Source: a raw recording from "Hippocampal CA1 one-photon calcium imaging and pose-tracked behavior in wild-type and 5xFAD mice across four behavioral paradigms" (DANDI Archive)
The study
A collection of miniscope recordings from dorsal CA1 of freely moving mice in three open-field paradigms and a contextual fear task, made for asking how CA1 cells represent place, movement, objects and context across days, genotypes and treatments.

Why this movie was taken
One of many sessions, not chosen for what it shows. Wild-type female H07, 7 months, explores a 44 x 44 cm arena with four fixed objects, day 2 of 4. GCaMP6s (AAV, CAG promoter) brightens as calcium rises in active neurons; imaging is through a GRIN lens. Left: fluorescence, fixed contrast. Right: local dF/F above each pixel's 30th percentile, diffuse background removed, black 0 to white +15.3%; field-wide changes show only on the left. The 59.43 s excerpt starts 31 s into the session; 178 frames, each averaging 10 (about 0.34 s), so fast events are blurred. Pixels 2.12 µm; motion-corrected, lossy compression. Scored behaviour: fast 0-2 s, mostly slow to 36 s, fastest about 36-46 s, then slower; object 4 at 13.8-14.5 s; centre zone 15.6-37.8 s; corner from 47.2 s. The animal is not shown.

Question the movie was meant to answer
Which cells change in fluorescence, when, and does this relate to movement, position or object visits?

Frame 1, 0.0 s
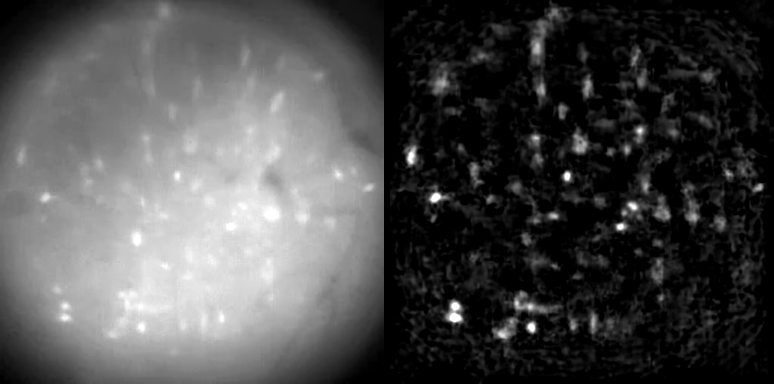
The recording looks down through a GRIN lens onto dorsal CA1, where pyramidal neurons fire sparsely and many act as place cells, driven by CA3 and entorhinal input and held in check by local interneurons. Spikes, especially bursts, open voltage-gated calcium channels. GCaMP6s binds the calcium and brightens, then fades over a second or more, so each signal outlasts its spikes. The CAG promoter is not specific to pyramidal cells, so interneurons or even glia could also be labelled. The experiment asks which cells become active as the mouse moves, changes position and meets objects.

Now, while the mouse is scored as moving fast, a scattered minority of cells holds raised calcium. The strongest dF/F comes from a close pair near the lower-left edge, with single somata near the left margin, mid-field and lower down. Brightness alone does not mean activity: the largest bright cell, right of centre, barely registers in dF/F, so it probably has high resting fluorescence from strong expression or sustained calcium. Fainter elongated signals in the upper field are probably processes or out-of-focus cells, and dark patches on the right are probably blood vessels. One frame cannot separate rising from decaying transients, or link any cell to running.

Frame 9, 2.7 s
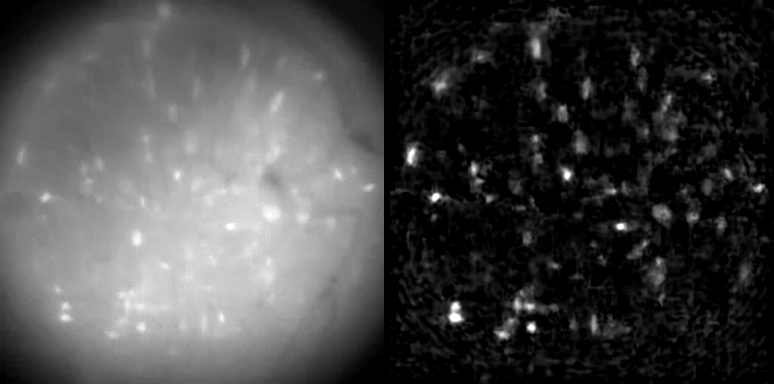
A few neighbouring CA1 neurons fire in a staggered order as the mouse's fast bout ends, each producing a brief calcium transient. In the cluster just left of the large bright cell, one soma is already high at the start and fades over about 1.5 s. A neighbour above it switches on by 0.3 s, peaks near 1.0-1.3 s and is almost gone by 2.7 s; a third, below, peaks around 1.0 s. Quick rise and slower decay fit short spike bursts followed by calcium clearance and GCaMP6s unbinding. The sequence could reflect place fields crossed in turn, but one pass without a position trace cannot show that.

The lower-left pair, the left-margin cells and a soma beside the fading cluster stay high throughout, suggesting repeated firing or slow baseline elevation rather than single bursts. The diffuse fluorescence also dims slightly by 2.7 s, probably from reduced neuropil and out-of-focus activity as the animal slows, though one coincidence proves little.

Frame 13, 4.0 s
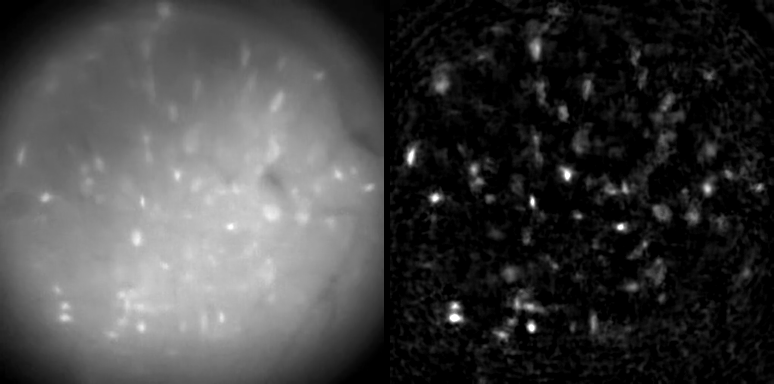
A different small set of CA1 cells is recruited while the mouse is scored as mostly slow, so activity passes to new neurons instead of simply dying down after the run. A soma to the right of the large bright cell and slightly above it rises by 3.0 s, peaks around 3.4-3.7 s and begins to fade by 4.0 s. A narrow cell left of mid-field is barely detectable at 3.0 s and keeps climbing through 4.0 s; a one-second climb suggests spikes continuing across several frames, adding calcium faster than it is cleared. A weaker cell between mid-field and the old cluster appears at 3.4 s and holds.

These staggered onsets in separated cells argue against one shared population burst, though averaging could hide fast synchrony. Location, heading or internally generated activity could each be driving them. The lower-left pair and mid-field soma remain high, strengthening the case for sustained firing or baseline elevation, while the diffuse fluorescence sinks slightly further.

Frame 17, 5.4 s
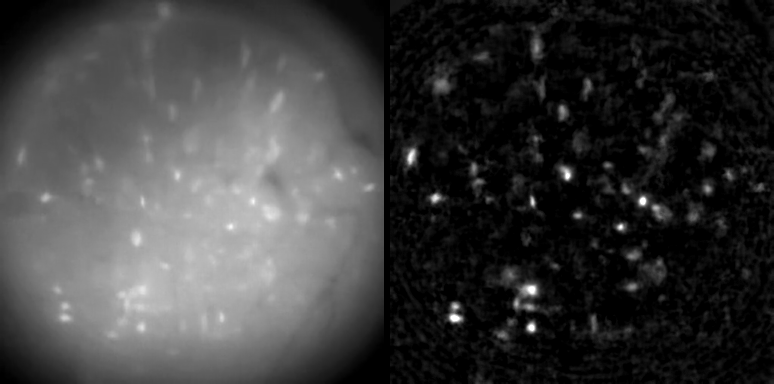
Two more CA1 neurons join the active set while the mouse is still scored as mostly slow, as cells recruited earlier let their calcium fall. In the lower-left group, a soma above the persistently bright one is clearly up by 4.7 s and stays high through 5.4 s. The steep onset fits a spike burst; the hold could be continued firing or simply slow GCaMP6s unbinding. A compact soma touching the upper-left side of the large bright cell appears at 5.0 s and is strong by 5.4 s, so it is probably still loading calcium.

Meanwhile, the narrow cell left of mid-field stops climbing and dims by 5.4 s, and the soma right of the large bright cell keeps decaying, which fits spiking that has ended. A weaker cell above the old cluster rises and fades between 4.4 and 5.4 s.

This turnover without scored running suggests that speed alone does not select these cells; location or internal state could.

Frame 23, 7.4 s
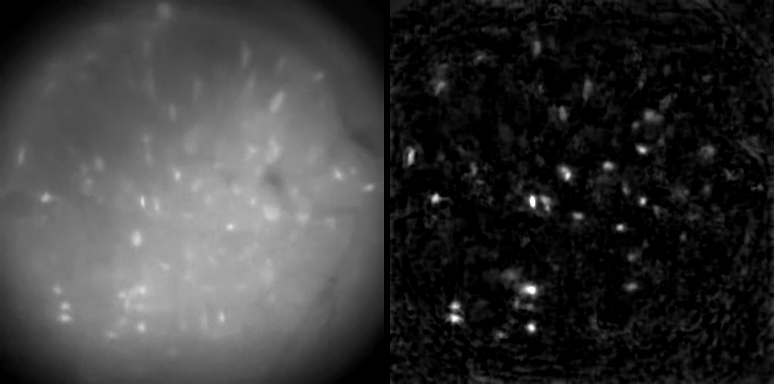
CA1 activity keeps passing between small sets of cells during scored slow behaviour, and two neurons show that a cell can be recruited again within seconds. The narrow cell left of mid-field, which had been dimming, climbs again from 6.0 s and stays strong from 6.7 to 7.4 s, so it has probably fired a second group of spikes before its first calcium load cleared. The soma above the old cluster that rose and faded around 5 s likewise returns by 6.7 s. A neighbour just to the right of the narrow cell is faint at 6.4 s and clear by 6.7 s; this later onset could mean shared input, but in other freely moving mice adjacent CA1 cells have no more similar place fields than distant pairs (PMC12933062).

A soma above the large bright cell switches on abruptly at 5.7 s, then fades slowly, while the compact soma touching that cell stays high until about 6.4 s and decays. A blurred signal farther up, visible from 6.4 s, is probably an out-of-focus cell.

The lower-left cells stay high, although the upper of the close pair has weakened since 4.0 s, so their prolonged signal remains ambiguous between repeated firing and raised baseline.

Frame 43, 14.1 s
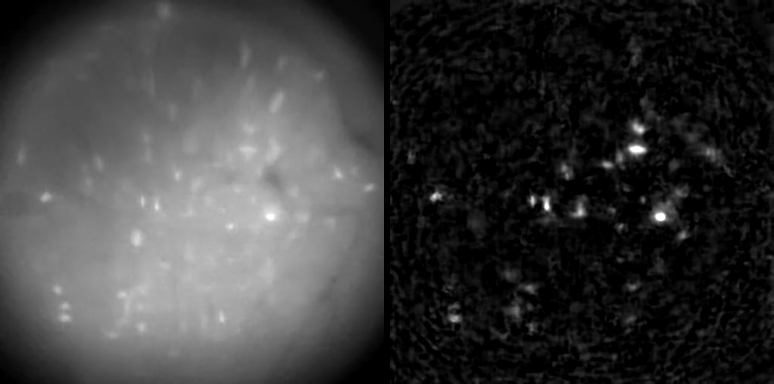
Just before the mouse is scored at object 4, CA1 recruits a new, strong group of cells on the right side of the field. A compact soma within or overlapping the large bright cell, barely raised at 13.1 s, is intensely active by 13.4 s, probably from a strong spike burst. If it is the same cell, it is not simply a high-baseline cell that stays silent. Two sites above it brighten in the same 0.34 s frame: the upper one had been silent, and the broader one gains a left-hand neighbour beside an already active soma. This common onset precedes the scored visit (13.8-14.5 s) by about 0.4 s, so approach, position or shared input fits at least as well as object contact, and one visit cannot separate these.

Before this, activity shifted gradually. The narrow cell left of mid-field faded until about 10 s, then brightened together with its right-hand neighbour at 10.4-11.4 s; from 13 s the narrow cell falls faster. The two can share drive without being locked together.

The lower-left cells decline over several seconds, well before the object visit, along with the diffuse fluorescence. Their long signal was therefore not a fixed baseline; prolonged firing that tapered off is more likely.

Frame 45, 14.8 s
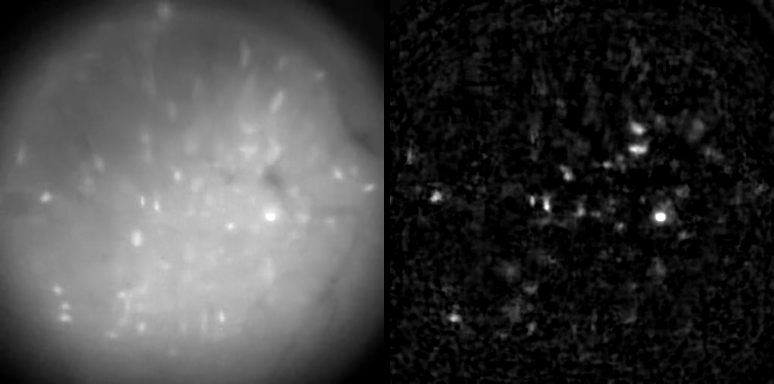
The cells recruited just before object 4 now separate by how long they hold calcium. The compact soma at the large bright cell stays intensely active through 14.8 s, just past the scored visit, and is probably still firing, although slow GCaMP6s unbinding could also carry the signal and the dF/F display is clipped there. The broad site above it dims steadily and by 14.8 s resolves into two unequal lobes, supporting the idea that two neighbouring cells contribute to it, while the soma above that barely falls. A cell between mid-field and this group also fades, so the group does not share one time course.

Diffuse fluorescence rises by about 15% from 13.1 to 14.8 s, with a fractional rise no stronger in the lower field than the upper. More neuropil and out-of-focus activity is the likely cause. Mean speed increases from 1 to only about 4 cm/s over 14-16 s, so slight movement accompanies the rise, although the first part comes before that interval. A faint, broad signal at upper right, clearer from 14.4 s, is probably an out-of-focus cell.

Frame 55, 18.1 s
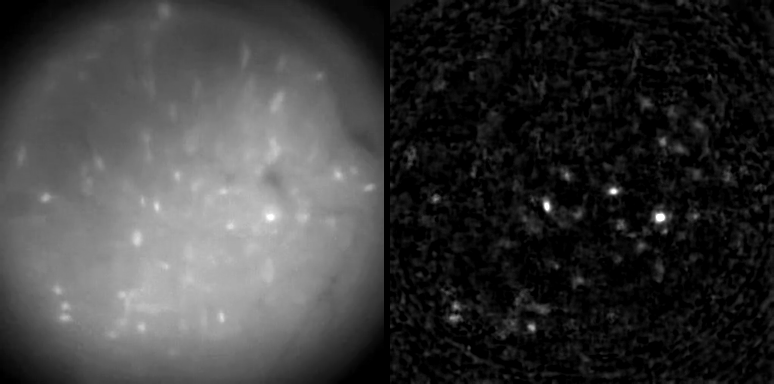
As the mouse enters the scored centre zone, CA1 drops most of the cells recruited near object 4 and brings in others. The two sites above the large bright cell fade by about 17.1 s, as expected when spiking ends and GCaMP6s unbinds. The compact soma at that cell instead stays intense for more than four seconds; its dF/F spot shrinks until about 16.8 s and is larger again by 18.1 s, so renewed spiking is likelier than slow decay alone. This weakens a strictly object-bound reading, since its signal long outlasts the visit.

A soma between this cell and the old left-hand pair is weak at 17.5 s and strong by 17.8 s, consistent with a fresh burst. It is the soma that burst at 0.3 s, when the mouse was running by the wall, so neither running nor one zone alone explains its firing. In the left-hand pair, the right cell intensifies as its neighbour fades away, so the two can also fire independently.

Diffuse fluorescence falls again after about 16 s as mean speed drops from 4 cm/s, so this small, temporary rise follows slight movement, as the larger signal did after the opening run.

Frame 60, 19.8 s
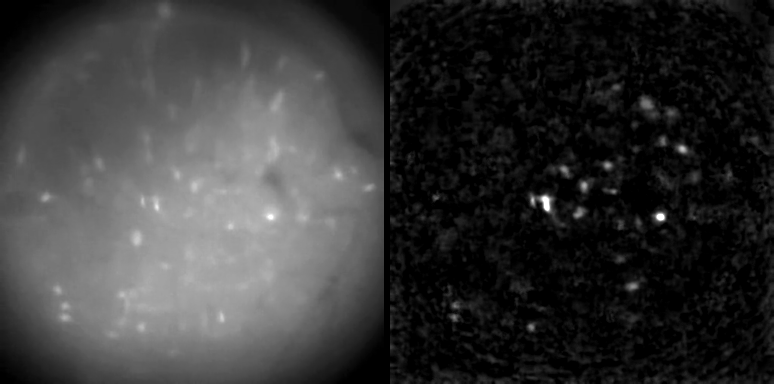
As the mouse continues slowly through the centre zone, CA1 recruits several mid-field neurons almost together, a tighter onset than most earlier turnover. Between the left-hand pair and the large bright cell, about four weak or undetectable somata rise from 18.5 s, are clear by 18.8-19.1 s and mostly hold through 19.8 s. Shared excitatory drive or a brief release from inhibition could explain this, perhaps during a sharp-wave ripple or from overlapping place fields; frame averaging cannot separate these.

The soma that burst at 18.1 s fades over the same period, consistent with ended spiking. In the left-hand pair, the right cell strengthens and gains a shoulder, probably an adjoining cell or dendrite, and its neighbour becomes distinct again by 19.8 s, so the two can also be active together. A soma at upper right and one lower down join at about 18.8 and 19.5 s. The compact soma at the large bright cell remains intense, but its spot shrinks, probably as calcium begins to fall.

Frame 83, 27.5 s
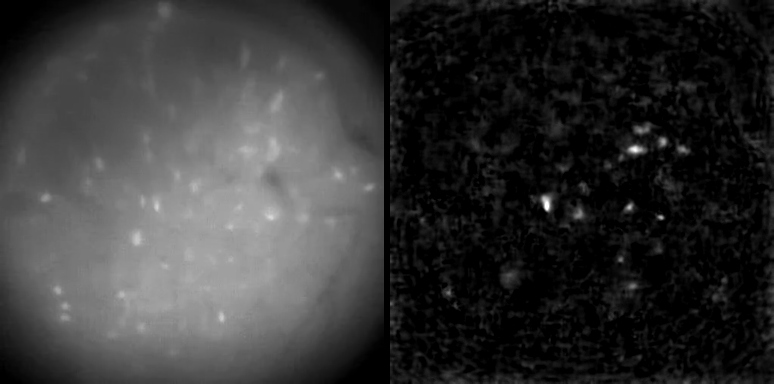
The CA1 cell recruited near object 4 winds down in steps, while other neurons carry the activity through the centre zone. The compact soma's dF/F spot shrinks until about 20.8 s, swells again at 21.2-21.8 s as fresh spikes would make it do, and then shrinks to a small remnant by 27.5 s. Elevated for over ten seconds, it therefore probably fired repeatedly and then tapered off, since a single burst's GCaMP6s decay should be shorter. In the raw fluorescence, a broader glow remains as the sharp spot dims, favouring a separate cell overlapping the large one.

In the upper right, one soma is strong at 21.2 s and weakens by 24.8 s. To its left, the two adjacent cells that formed the broad site near object 4 return without an object visit, the right one by 25.9 s and the left one by 27.2 s. The mid-field somata that rose together fade unevenly, so any shared drive was brief. In the left-hand pair, the right cell persists while its partner disappears by 26.2 s.

Because this turnover occurs within one zone during mostly slow movement, centre-zone occupancy alone cannot explain it; finer position or internal state could.

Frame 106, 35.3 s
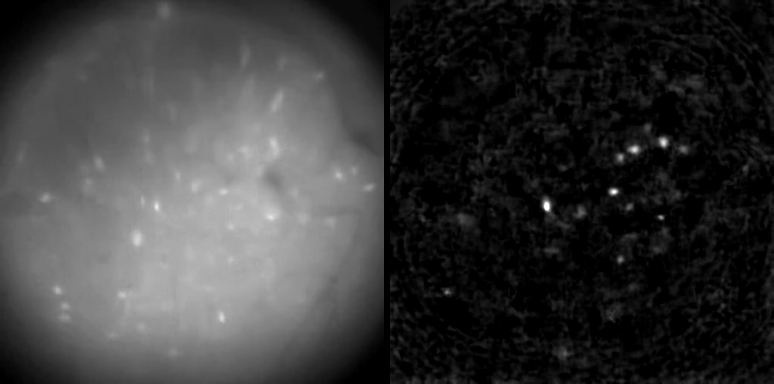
The CA1 neuron recruited near object 4 fires again while the mouse is still in the centre zone, with no object visit scored. The compact soma overlapping the large bright cell rebounds from its small remnant from 27.9 s, peaks near 28.9 s and again at 30.6 s, then falls to a weak signal by 33.9 s. Two further groups of spikes probably reloaded its calcium, and firing tied strictly to object 4 becomes less likely; a place field re-entered or internal drive remains possible.

In the upper right, activity alternates between neighbours: the left site fades after 27.5 s and only its left-hand cell returns at 34.6 s, while the soma to its right is strong from 27.9 s, dips, and surges again at 31.9-33.9 s. The mid-field soma to their lower left, which burst at 0.3 and 17.8 s, fires again at 29.2 s, more strongly by 32.2 s and once more at 34.9 s. The right cell of the left-hand pair remains high throughout.

Diffuse fluorescence steps up by about 7% at 33.9 s and keeps rising while mean speed is still near 1 cm/s. Arousal, or a small movement hidden by the two-second average, could account for this.

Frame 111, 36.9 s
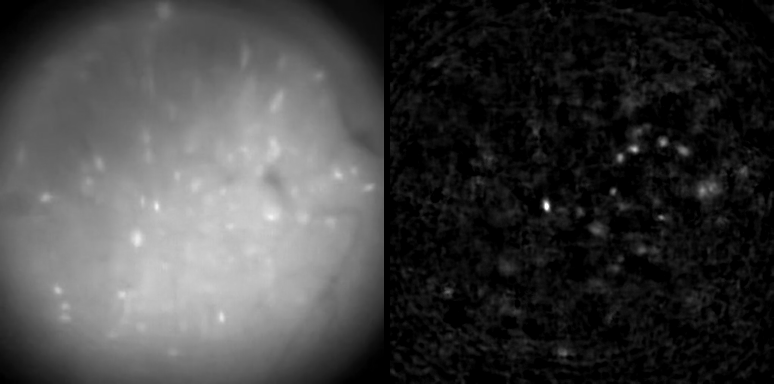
CA1's compact active set winds down as the mouse shifts from slow to fast movement, while the tissue as a whole brightens. The mid-field soma that fired again at 34.9 s fades steadily from 35.3 to 36.9 s, as expected once spiking stops. In the upper-right group, the lower-left and rightmost cells rise around 35.6-35.9 s while the soma between them that surged earlier is already fading. All then weaken somewhat, so their firing overlaps without sharing one time course. The right cell of the left-hand pair stays high across the change in speed.

Diffuse fluorescence climbs by about 13% between 35.3 and 36.9 s, continuing a rise that began at 33.9 s. Together with its dimming after the first run and its small rise near 15 s, this suggests movement-linked neuropil and out-of-focus activity, perhaps led by arousal. Blood-related changes at running onset are nearer 1% in cortical cells carrying a calcium-insensitive protein (PMC12119086), so they are an unlikely main cause. Broad signals appear near the right margin at 36.6 s and below mid-field by 36.9 s, probably from deeper cells or local neuropil becoming active. They coincide with the scored speed-up, but changing position could drive them equally well.

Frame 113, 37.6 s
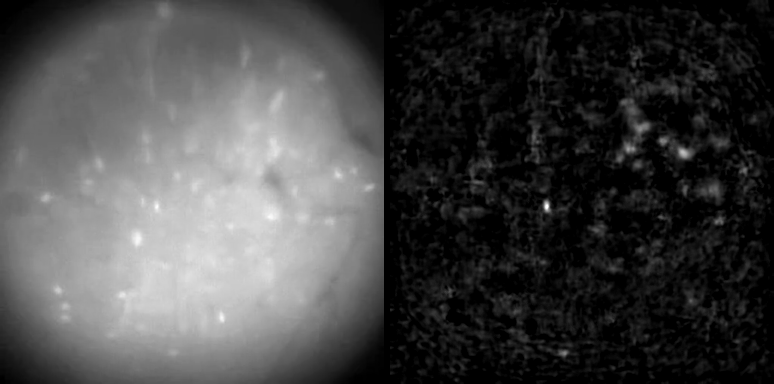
CA1 keeps changing its active set as the mouse runs and nears the end of its scored centre-zone stay, with one upper-right neuron strengthening while its neighbours weaken. The rightmost soma of that group brightens by 37.3 s and stays strong at 37.6 s, so it has probably fired again. The soma to its left keeps fading, and the mid-field soma that fired again at 34.9 s is essentially gone by 37.3 s, as expected once spiking stops.

By 37.6 s, broad, patchy signals appear above the group's left members, probably from out-of-focus cells or dendrites joining in. Faint streaks along vessel-like edges emerge at the same time. No sideways displacement above about 1 µm can be detected, so a change in focus, or in the light from these structures themselves, is likelier than lateral brain motion.

Diffuse fluorescence climbs by a further 8% in 0.7 s, consistent with the proposed movement link, but the broad patch below mid-field fades, so local signals do not all follow speed. The right cell of the left-hand pair remains active.

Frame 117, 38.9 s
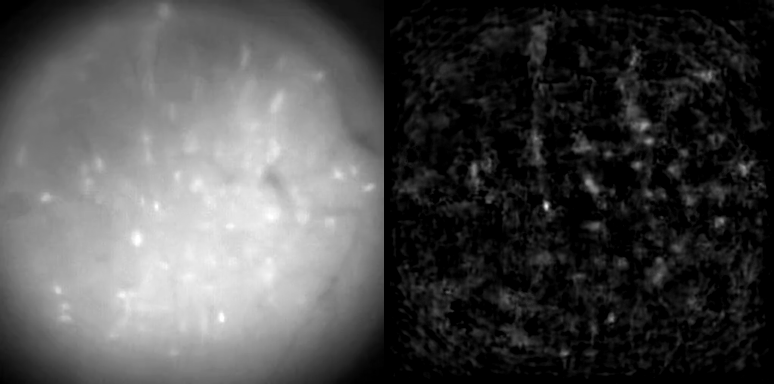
CA1 activity changes from a few strong cells to many weaker, scattered signals as the mouse leaves the scored centre zone at 37.8 s and keeps running. The rightmost upper-right soma fades steadily through 38.9 s, as expected once its spiking ends. A compact soma below the group's left members jumps up at 37.9 s and decays over the next second, fitting a short burst. The broad patch above it also peaks around 37.9-38.3 s but declines less. An elongated signal in mid-field appears only at 38.9 s, so recruitment remains staggered.

Diffuse fluorescence keeps climbing, by about 7% from 37.6 to 38.9 s, as speed approaches its highest, strengthening the movement association. Greater neuropil and deep-cell activity could produce both this glow and the blurred local signals, though a slight focus change could contribute to the upper vertical streak. The right cell of the left-hand pair finally weakens by 38.9 s. Leaving the zone could drive this turnover, but running changes at nearly the same time.

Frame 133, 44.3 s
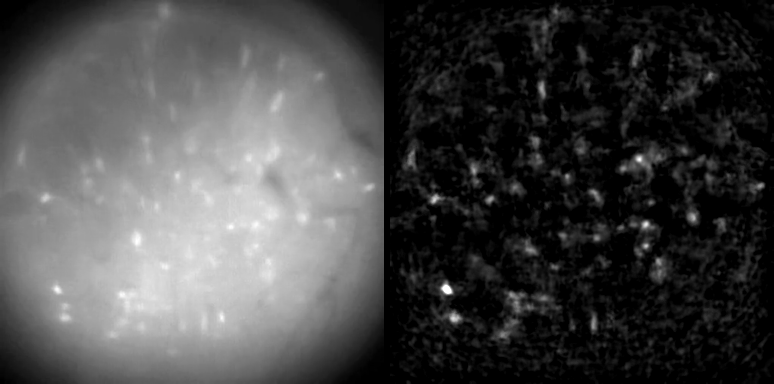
CA1 keeps handing activity between cells as the run passes its peak, about 18 cm/s at 38-40 s, and slows, and one lower-left cell from the first fast bout is recruited again. The lower soma of the opening pair rises from 41.6 s and is clear by 43.3 s, while its former partner stays dark. Above them, a different soma that was dark in the opening run jumps from undetectable at 41.6 s to intense by 43.3 s and is probably still firing at 44.3 s. The earlier run did not engage it, so speed alone cannot explain it; a place field entered during running could.

Beside the dark vessel right of centre, one soma rises by 40.0 s and its left neighbour by 40.6 s; the left fades over two seconds and the right more slowly. Another soma above them peaks near 43.5 s, then declines, which fits staggered bursts. The straight row of spots at 41.6-42.6 s could be several cells or a process. The right cell of the left-hand pair decays to near silence by about 43 s.

Diffuse fluorescence holds near its peak to about 41.6 s, then falls as speed drops to about 10 and then 6 cm/s, so the movement link holds with a short lag. Sharp cell bodies gain almost no contrast while the haze is brighter by nearly half, so extra blurred light from neuropil and deep cells fits better than brighter illumination.

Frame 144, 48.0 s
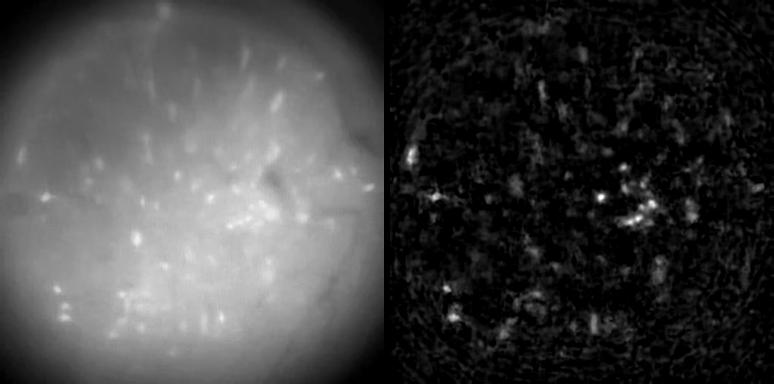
CA1 gathers its activity into a compact group of neighbouring cells as the mouse slows and enters the scored corner. A soma left of the dark vessel rises by 45.7 s and fades after 46.7 s. A compact soma farther left then climbs from faint at 46.3 s to intense at 46.7 s, consistent with a strong burst, and is declining by 48.0 s. Between these cells and just below them, a curved signal at 46.3 s is joined by several distinct spots by 47.3 s, which form a tight chain by 48.0 s. Shared excitation, perhaps during a sharp-wave ripple, could recruit such neighbours, as could overlapping place fields, although nearby CA1 cells show no general tendency to share fields in other work (PMC12933062); some spots may be dendrites. Recruitment starts before the corner is scored, so approach or slowing fits as well as corner occupancy.

In the lower-left group, the newly active upper soma fades while the lower one persists, and an elongated left-margin cell, also high in the opening run, strengthens. Scattered weak signals thin out. Diffuse fluorescence rebounds briefly at 46.3 s, then dims further as speed falls towards rest, again broadly in step with movement.

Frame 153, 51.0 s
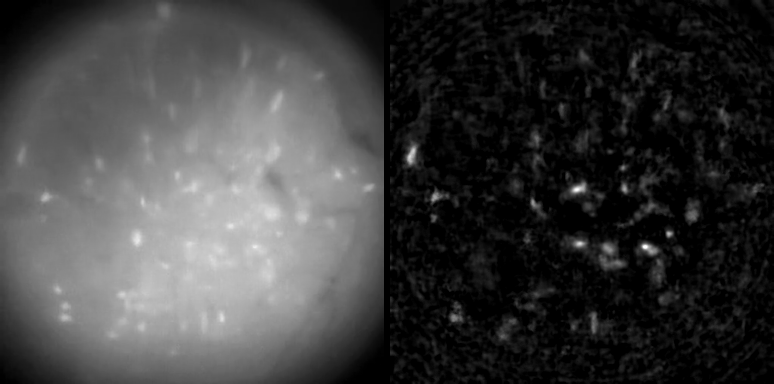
While the mouse stays in the scored corner at slower speed, CA1 passes activity from the compact chain to successive neighbours below and to its left. The chain fades after 48.3 s and is only a faint arc by 51.0 s, as expected after brief spiking, and the compact soma to its left fades more gradually. Just below, one soma starts by 48.3 s, dips slightly near 49.4 s and strengthens to about 50.0-50.4 s, suggesting repeated spikes; the same soma fired briefly at 43.6 s along the wall, so it is not specific to the corner. Its upper-right neighbour is suddenly intense at 49.0 s and decays after 49.7 s. A broad pair farther left emerges at 50.4 s, and two more sites are bright by 51.0 s.

A ripple could help explain the chain, but onsets spread over nearly three seconds cannot be one ripple; small position changes or successive internal events fit better. This turnover also shows that corner occupancy alone does not fix the active set. The lower-left group fades, yet the left-margin cell stays active. Diffuse fluorescence dips, recovers by about 6% at 50.4 s and falls back by 51.0 s. Mean speed over 50-52 s is about 4 cm/s, so this small rise accompanies slight movement.

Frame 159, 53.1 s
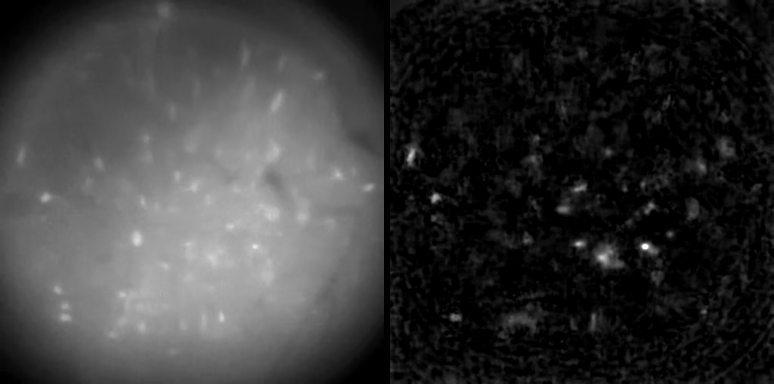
CA1 narrows its activity while the mouse stays in the scored corner, as one neuron keeps its calcium high and a neighbouring group is re-engaged. The soma just below the old chain intensifies to about 52.4 s and remains strong at 53.1 s, so continued spiking is likelier than slow GCaMP6s unbinding. Its upper-right neighbour keeps fading, as expected after a burst has ended. The broad pair farther left changes little until 52.4 s, then brightens over the next 0.7 s, probably through fresh spikes in at least one cell.

Within the faint arc, one spot brightens modestly by 52.4 s and fades again, suggesting a weak reactivation of only part of the chain. A mid-field soma fades by 53.1 s as a blurred site to its lower left appears. Soft signals near the right margin and low in the field emerge around 52.7 s, probably from out-of-focus cells.

Diffuse fluorescence falls again, so its recent recovery was brief, while the strongest cell stays active: the local and field-wide signals are partly independent.

